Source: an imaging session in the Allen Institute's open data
# Somatostatin cells that wake for a film, fall silent together and depend on where the eye points

For an hour, most of the eight somatostatin (Sst) interneurons in this patch of mouse visual cortex looked like feeble cells. Photographs flashed on a screen thousands of times, and the cells answered with small signals and an occasional burst. Then a film began, and the typical cell's average calcium signal rose about ninefold, although the mouse never took a step.

Part of the apparent caprice of these cells turned out to be orderly. In the clearest case, a cell's response to one photograph changed fifteenfold as the eye drifted by a few degrees. Several cells answered repeats of a picture better than its first flash. And even during the film, cells hundreds of micrometres apart sometimes dropped out together for about a second, missing scenes that normally drove them hard.

## The cells and the experiment

Sst cells are inhibitory neurons that collect excitation from nearby pyramidal cells and return inhibition, mostly to dendrites. Other work has established three properties that matter here. Their excitatory synapses start weak and strengthen with repeated use, so their inhibition arrives late (J Neurosci 2023, PMC10601374). They prefer strong, high-contrast stimuli. And they exchange inhibition with VIP interneurons, which prefer weak stimuli (eLife 2020, PMC7591255).

These eight cells lay 275 µm deep in primary visual cortex, probably in lower layer 2/3, in a field about 350 by 400 µm. They carried the calcium indicator GCaMP6f and were imaged 31 times a second. Activity is given as the percentage rise in fluorescence, an indirect measure that exaggerates bursts and can miss single spikes.

The mouse, a male of nearly seven months, had been trained to report picture changes using a different set of photographs. It had met the present eight in only three earlier sessions. On this day it watched passively, with no lick spout and no reward. A picture appeared for 250 ms every 750 ms, typically in a series of about twelve flashes before another replaced it. The hour held 355 changes and 203 omitted flashes. Five minutes of grey screen came before and after, and the session ended with ten repeats of a 30-second film. All measurements below come from this one session.

## A film recruits cells that flashes barely reach

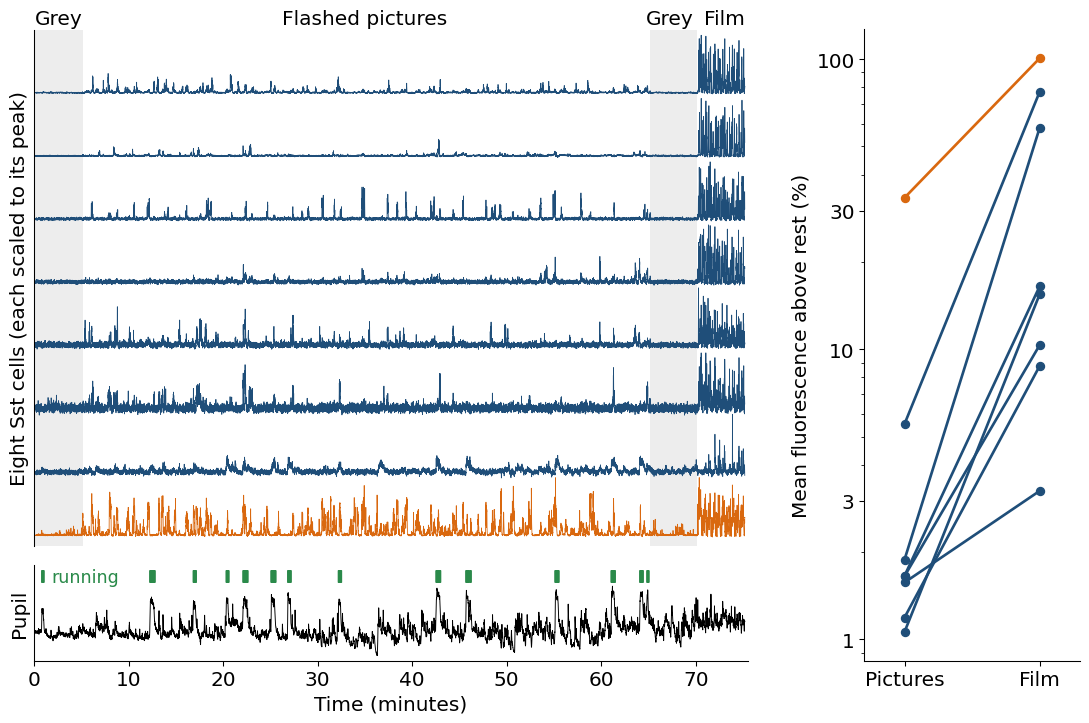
One unusual cell, discussed later, is orange throughout. The slow bumps in the trace above it probably reflect brain movement.

On the grey screen, seven of the eight cells produced no detectable calcium event (a rise of roughly 10% or more) in nearly ten minutes. Flashed pictures drove all eight, but modestly: the response to a cell's best picture ranged from 2% to 62%, with a median of 6%. The cells broadly agreed about which pictures were effective. One photograph was the favourite of four cells, and another excited none.

During the film, the median cell's average signal was 16% above rest, against 1.7% during the pictures. The increase ranged from 3-fold to 31-fold in seven cells; the eighth, plotted at 2-fold, drifted too much in brightness for a firm figure. Two cells gave about as much total signal in five minutes of film as in the whole hour of pictures, and a third gave more than twice as much. The response followed the film's content. Single repeats resembled one another with correlations of 0.67 to 0.81 in seven cells and 0.42 in the eighth, and all eight were quiet through two passages that made up 23% of the film.

Arousal is unlikely to explain the jump. The pupil was a fifth wider during the film, but the median increase was still about eightfold against still periods with a similar pupil size. It was ninefold against only the last ten minutes of pictures, which argues against slow drift of the focus. Other explanations do account for much of it. Pictures occupied the screen only a third of the time, which alone could shrink the advantage to threefold, and several were poor stimuli. Against each cell's best picture, the film won in six cells, by a median across all eight of only twofold.

One possible mechanism for the remainder is that continuous motion keeps pyramidal cells firing long enough for their synapses onto Sst cells to strengthen, whereas a quarter-second flash ends too soon. This is a guess, because film and pictures also differed in content and familiarity.

The response faded with repetition. Seven cells lost 16–48% of their signal between the first three and last three film repeats. The eighth did the opposite, barely responding until the third repeat.

## Preferences are local, but lapses are shared

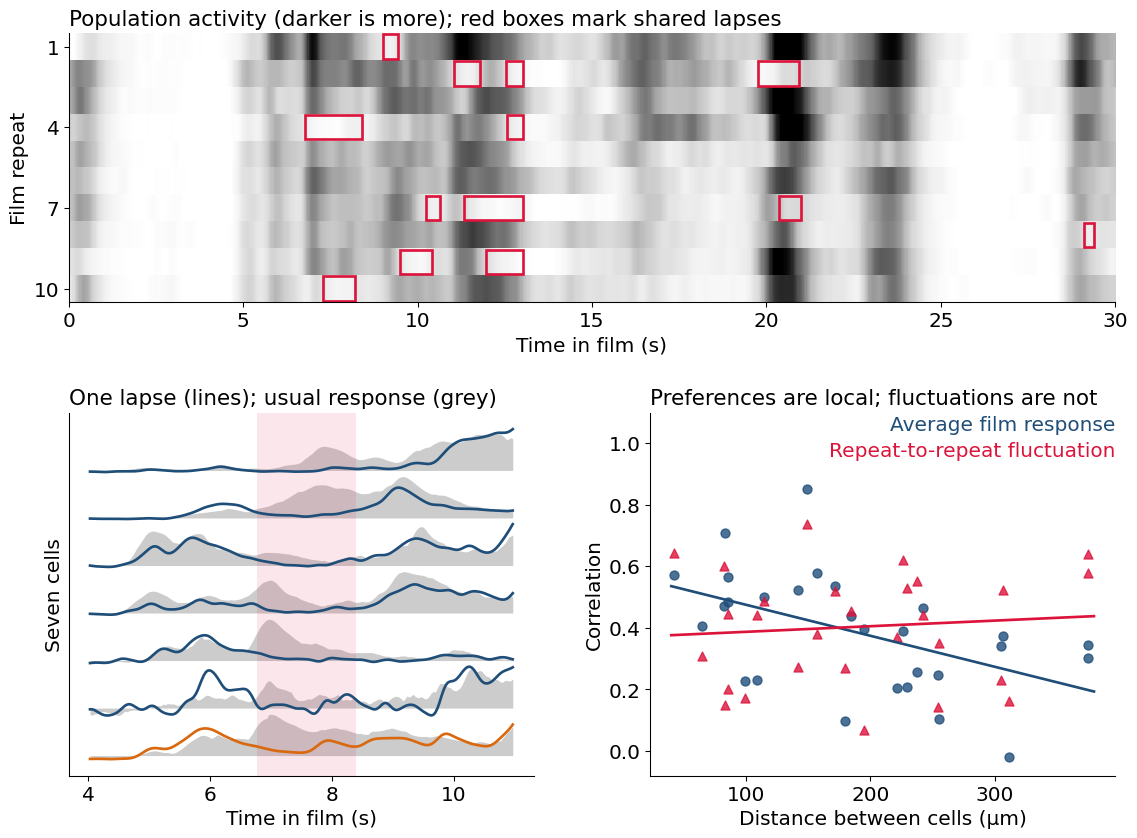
Neighbouring cells liked similar moments of the film (lower right). The average responses of cells less than 120 µm apart correlated at 0.46, and those of cells more than 220 µm apart at 0.27. Random rearrangements of the cells' positions gave so steep a decline only 0.5% of the time. The trend survived the removal of any one cell, and stronger subtraction of the glow from surrounding tissue. Picture preferences showed a weaker trend in the same direction. The simplest explanation is the cortical map of visual space: neighbours draw on overlapping pools of pyramidal cells and so watch overlapping parts of the screen.

Fluctuations from one repeat to the next showed no such decline. They correlated at 0.38 in near pairs and 0.43 in far pairs. The two most distant pairs, 375 µm apart, reached 0.58 and 0.64.

The most striking fluctuations were collective lapses (red boxes). On 13 occasions, spread over seven repeats, the combined activity of the seven reliable cells fell below 40% of its usual level during a normally effective scene. Lapses lasted 0.3 to 1.7 seconds and took up about a tenth of the time in such scenes. Cells fluctuating independently would have produced 0.5 lapses on average, and never produced more than four in 500 shuffles. During a lapse, six of the cells kept only 14–26% of their normal signal. The surrounding mesh of Sst axons and dendrites fell to 17%, so the silence probably extended beyond the cells in view.

The mouse was not blinking or running, and the brain image moved by less than 2 µm. Gaze is an unlikely cause, because the repeat with the most similar eye position typically showed a full response. The pupil did give a clue. In 11 of the 13 lapses, against about seven expected by chance, it was shrinking faster, or widening more slowly, than at the same point in other repeats.

Rapid pupil changes are known to track activity in noradrenergic axons in cortex (Nat Commun 2016, PMC5105162). A reasonable guess is that brief dips in arousal interrupt the sustained pyramidal firing on which Sst cells depend. Inhibition from VIP cells could also silence them, although VIP cells usually fire more when arousal rises. Neither partner was recorded. Whatever the cause, a mouse sitting still with open eyes can lose most of the Sst activity in a patch of cortex for a second at a time.

## A small shift of gaze changes which cell answers

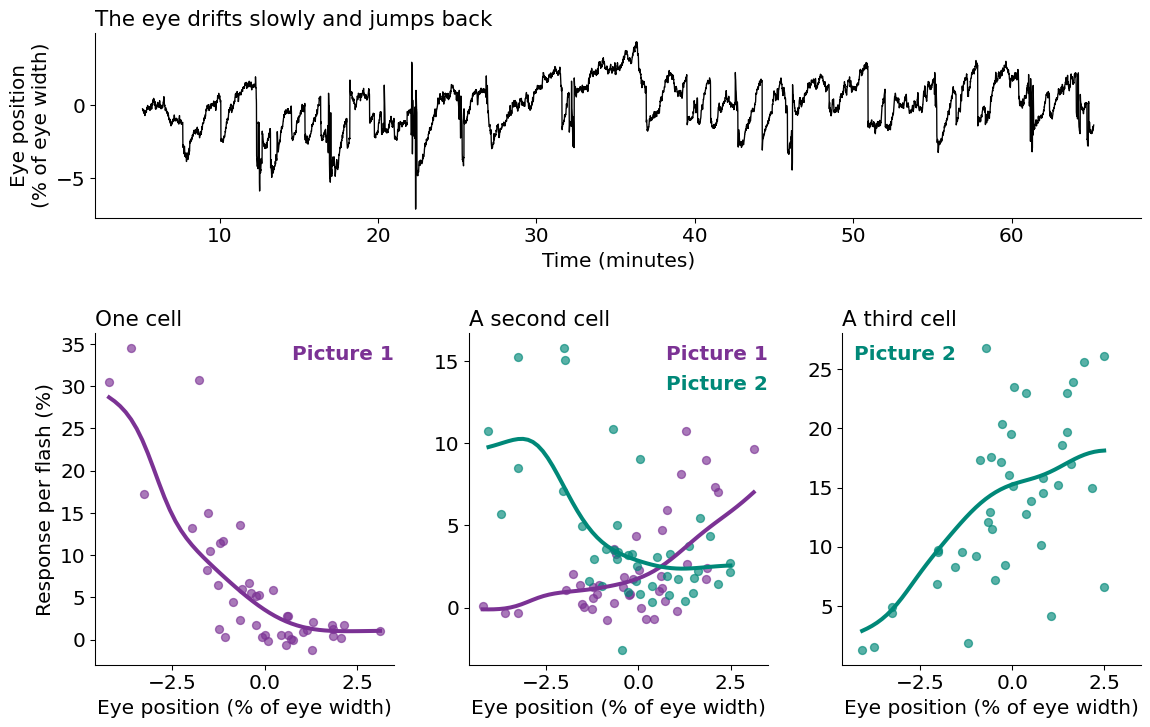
A cell often answered a picture vigorously through one series of flashes and ignored the same picture a few minutes later. Eye position explains a good part of this. The eye drifted horizontally for a minute or more and then jumped back; 28 of the 31 jumps made while the mouse sat still went the same way. Its usual range was about 5% of the width of the eye, very roughly 5–10 degrees.

Each dot in the lower panels is one series of flashes, and the three cells are among the clearest cases. The first answered a picture with a 14% rise when the eye was in one outer third of its positions, and with 0.9% in the opposite third. The second cell's response to the same picture moved the other way, from 0.5% to 5.0%. Meanwhile its response to another picture fell from 7.6% to 2.4%, so its preference between the two reversed.

Across all eight cells, eye position predicted a median of 24% of the variation between series of the same picture, and up to 55%, in series withheld from the fit. Pupil size alone predicted at most 6%, and time in the session a median of 13%. Eye position was itself related to both. With both accounted for, it still added 16–45% in five cells, more than any time-shifted copy of the eye record achieved.

The direction of the effect is the strongest evidence that it is visual. Allowing for pupil and time, 11 of the 64 combinations of cell and picture showed a clear dependence, where chance would give about one. Four rose and seven fell with the same eye movement. A general change in alertness would tend to push them all one way, and a shift of focus would affect all of a cell's pictures alike. Without that allowance, falls outnumbered rises 14 to 3, so shared changes of state probably contribute too.

The probable mechanism is that the eye slides particular features of a photograph into and out of the region that excites each cell. Sst cells are often described as pooling broadly over their neighbourhood. These cells nevertheless kept enough spatial detail for a few degrees to change which of them responded. Their receptive fields were not mapped, so the features responsible are unknown.

## Several cells respond more to a second look

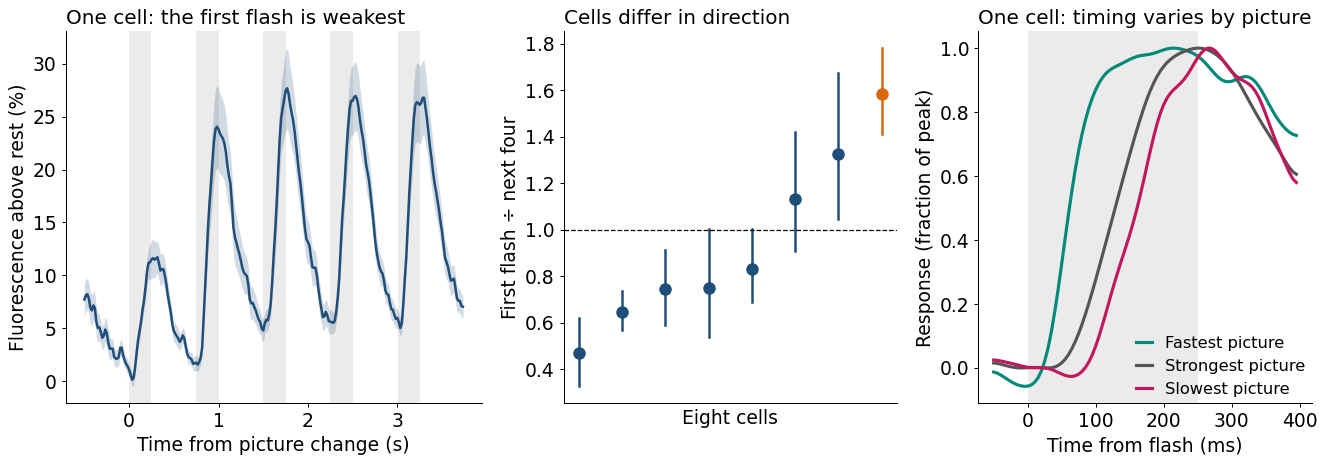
A new picture might be expected to evoke the largest response. In five of the eight cells it evoked a smaller one. After allowing for the fading signal from the previous flash, their first responses were 47–83% of their responses to the next four flashes. The difference was clear in three cells and marginal in two, and it had the same direction in both halves of the hour. The cell on the left, shown for its two best pictures, roughly doubled its response by the second flash and then held that level. The middle panel gives all cells, with 95% confidence intervals.

Leftover calcium could make the indicator more sensitive to a second flash. Among flashes with similar starting fluorescence, the first response remained clearly smaller in the two cells with the largest effect; in the other three this explanation remains open. In one of the two, the priming was specific to the picture. Its first response was 2.1% after another effective picture and 2.3% after an ineffective one, against 4.6% for repeats. In the cell on the left, some priming appeared to carry over between pictures.

This fits a memory held in the particular synapses that a picture has just used, lasting at least through the half-second gap. Alternatively, a change of picture may briefly excite VIP cells. In this task they are driven by unfamiliar images but suppressed by familiar ones (eLife 2020, PMC7043888), and the present pictures lay somewhere between. Either would leave pyramidal cells with less inhibition from these Sst cells just when the scene changes.

The rule was not universal. Two cells preferred the first flash, by factors of 1.3 and 1.6, and one showed no clear difference. The surrounding Sst processes also slightly favoured the first flash. A mixture of strengthening and weakening Sst cells has been reported during sustained stimulation, though there only 32% strengthened (Nat Commun 2022, PMC8873261).

Over days, Sst cells in layer 4 are known to respond more as a stimulus becomes familiar (J Neurosci 2021, PMC8287992). Within this hour, after allowing for gaze and pupil, responses grew in only one cell. They tended to decline in the other seven, including the three whose resting brightness was steady. No cell clearly signalled a missing picture: across the 203 omissions, fluorescence merely faded or stayed near rest.

The cells were also recruited in a staggered order. Averaged over pictures, they reached half their peak between 110 and 180 ms after flash onset, and each cell's time agreed to within about 30 ms between two halves of the data. They peaked at 245–360 ms, as the picture vanished or just after.

The picture could matter as much as the cell. In the right panel, one cell reaches half its peak at 60 ms for one photograph and 155 ms for another. Its strongest picture falls in between, at 125 ms, so speed was not simply a matter of response size. The picture that recruited this cell at 60 ms took 185 ms to recruit another. These times include the indicator's lag. They suggest that each picture engages its own set of pyramidal inputs, which bring different Sst cells to threshold at different rates.

## Arousal helps most cells, and one cell differs

The mouse ran in 14 short bouts during the pictures, covering 6% of flashes at about 4 cm/s. Responses were larger during running by a median factor of 1.7. But the eye also moved during running, and comparing flashes at the same eye position cut the factor to 1.3. The effect varied so much between bouts that it was uncertain in at least half the cells. In the single bout on the grey screen, the cells stayed essentially silent. Larger studies differ here: they found that running raises Sst activity even on a grey screen, though not in darkness (eLife 2016, PMC5030095; Neuron 2018, PMC5946730).

Smaller changes of state mattered too. While the mouse sat still, five cells responded 1.2 to 1.9 times as strongly when the pupil was widening as when it was narrowing. The other three showed no consistent gain. The five were the same cells that tended to grow with picture repetition. With so few cells this match could be coincidence, but it hints at a group that benefits from both sustained input and a favourable brain state.

The orange cell departed from the majority in several respects. It gave by far the largest picture responses. It preferred the first flash of a new picture, particularly when the previous picture had also excited it, and it responded 1.4 times as strongly after an omitted flash. On average it kept 61% of its signal during the shared lapses.

It was also the only cell clearly active on the grey screen, where it produced 35 separate bursts. The pupil narrowed around 28 of them, against about 19 expected by chance, and by 3.5% on average over all bursts. In the second grey period its activity was highest when the pupil was smallest (correlation about −0.5), although no such slow relation appeared in the first.

This cell may belong to a different Sst subtype, one that stays excitable when arousal falls. It might also be one of the few percent of labelled cells in this mouse line that are really fast-spiking interneurons (Front Neural Circuits 2013, PMC3857604). Both are guesses, and its strong signal makes its activity easier to detect than that of its neighbours.

## What this patch of cortex suggests

Eight cells in one mouse cannot establish proportions for Sst cells in general. The focus also seems to have drifted, dimming two cells by about 35% and more than doubling the brightness of another, so slow changes are the least secure results. The inhibition these cells deliver was not measured.

Within those limits, the cells appear to be governed at two scales. Which cell responds depends partly on its place in the cortex and on the exact position of the scene on the retina. How strongly the group responds depends on conditions shared across the patch, perhaps input that persists and a brain state that can change within a second. A cell that looks weak and unreliable under brief flashes may simply be meeting those conditions rarely.

